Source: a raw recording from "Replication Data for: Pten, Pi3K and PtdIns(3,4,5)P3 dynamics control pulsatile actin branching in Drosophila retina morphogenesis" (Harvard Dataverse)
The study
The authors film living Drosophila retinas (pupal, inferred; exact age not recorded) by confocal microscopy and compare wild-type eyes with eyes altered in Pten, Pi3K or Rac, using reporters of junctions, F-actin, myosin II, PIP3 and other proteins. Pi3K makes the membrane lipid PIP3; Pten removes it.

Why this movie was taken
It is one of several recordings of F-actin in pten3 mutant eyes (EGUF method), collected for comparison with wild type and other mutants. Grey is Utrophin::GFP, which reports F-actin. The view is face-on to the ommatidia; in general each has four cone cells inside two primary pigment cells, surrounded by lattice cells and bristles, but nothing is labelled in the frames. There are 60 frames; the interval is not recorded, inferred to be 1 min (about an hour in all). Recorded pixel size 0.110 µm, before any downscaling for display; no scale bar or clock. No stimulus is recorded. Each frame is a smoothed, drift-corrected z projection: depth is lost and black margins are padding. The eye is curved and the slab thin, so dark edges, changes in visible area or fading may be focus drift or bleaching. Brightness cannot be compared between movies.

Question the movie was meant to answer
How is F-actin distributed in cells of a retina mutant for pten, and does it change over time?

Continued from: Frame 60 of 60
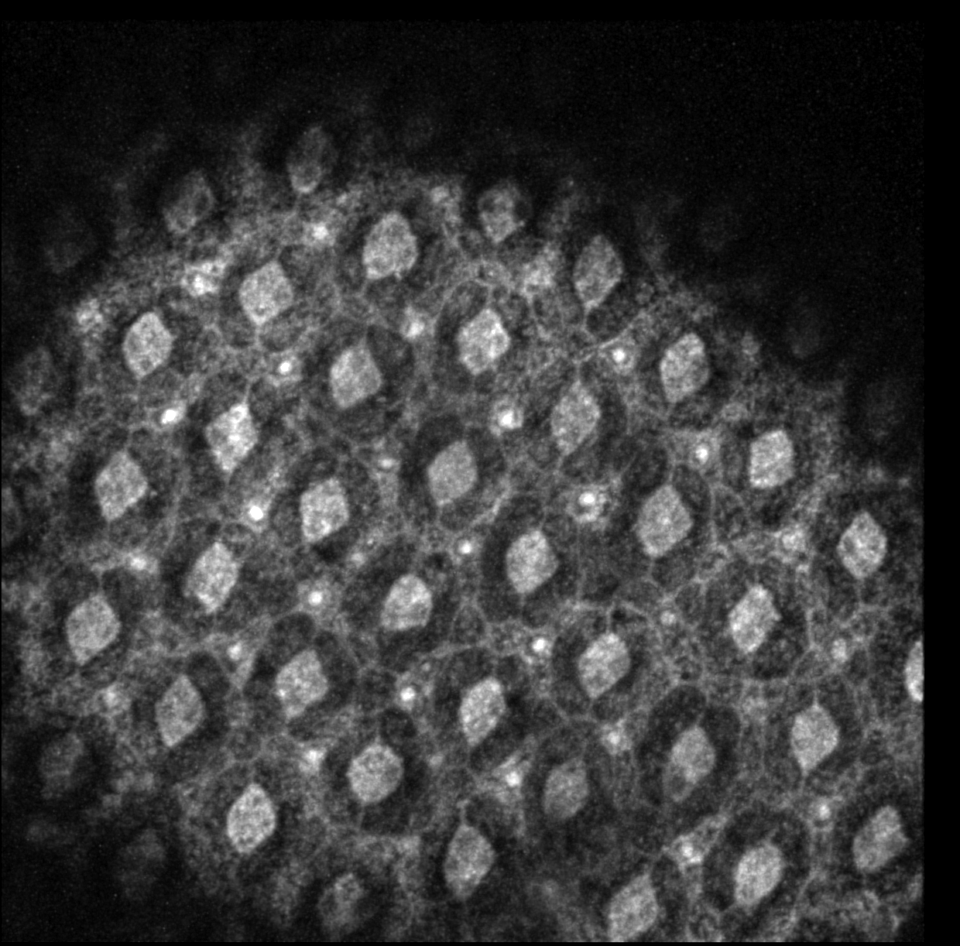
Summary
The retinal epithelium keeps a stable array of ommatidia while F-actin and cell outlines change within it. Cone cell quartets carry dense Utrophin::GFP caps, about 3.5 times the signal of the primary pigment cells around them, and lattice cells carry a changing meshwork alongside junctional actin. In other work, lattice-cell actomyosin pulses and contacts alternately contract and grow [PMC12848579], and cone cell shape depends mostly on contractile forces [PMC5443664]; no force or myosin was measured here.

Assuming 1 min per frame, quartets broaden, narrow and regain corners out of step throughout the hour. Near the right margin, lattice-cell contacts draw together into a star by frames 22 to 24 and reopen into a rounded cell face by frames 30 to 33, a cycle of about 10 min with no completed neighbour exchange. A bristle-like focus nearby persists in every frame while the strands around it come and go. Both margins brighten abruptly at frames 9 and 43 while the centre does not, probably resets of sampled depth; between these steps the upper margin mostly fades.

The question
The movie answers this partly. F-actin is densest in cone cell caps and bristle-like foci, sparse in primary pigment cells, and both medial and junctional in lattice cells. The caps outshine the primary cells by a similar factor (about 3.4) in two wild-type recordings from the same study and in another pten recording (about 3.6), so this arrangement is not by itself a sign of Pten loss. It does change: quartet outlines and lattice borders shift within minutes, with the closing and reopening contact the clearest case. In well-focused quartets the cap signal falls by about 15% over the hour, but bleaching and depth drift could explain that. Neither actin turnover nor PIP3 or Rac was compared between genotypes, so the movie cannot show what Pten loss contributes to the dynamics.

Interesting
1. The central quartet's cap has about 77% of its neighbours' signal in the first ten frames and 83% in the last ten, the gap narrowing as the neighbours fade. It could mean less cap actin, less reporter or a deeper apex. The dimness is fairly certain, the cause unknown. Test: phalloidin with a membrane marker, in full z-stacks.

2. One quartet at the lower right has a rounded dim lobe from frame 1 to 60, about the size one cone cell would occupy. That cell may hold less apical actin or sit deeper. Confidence is moderate. Test: mark cone cell junctions and measure actin per cell.

3. The lattice contact that closes and reopens may reflect a contraction followed by actin-driven expansion. Confidence is moderate for the shape change and low for the cause, with one example. Test: longer z-stack movies with myosin II and junction reporters, plus laser ablation for tension, in pten and wild type.

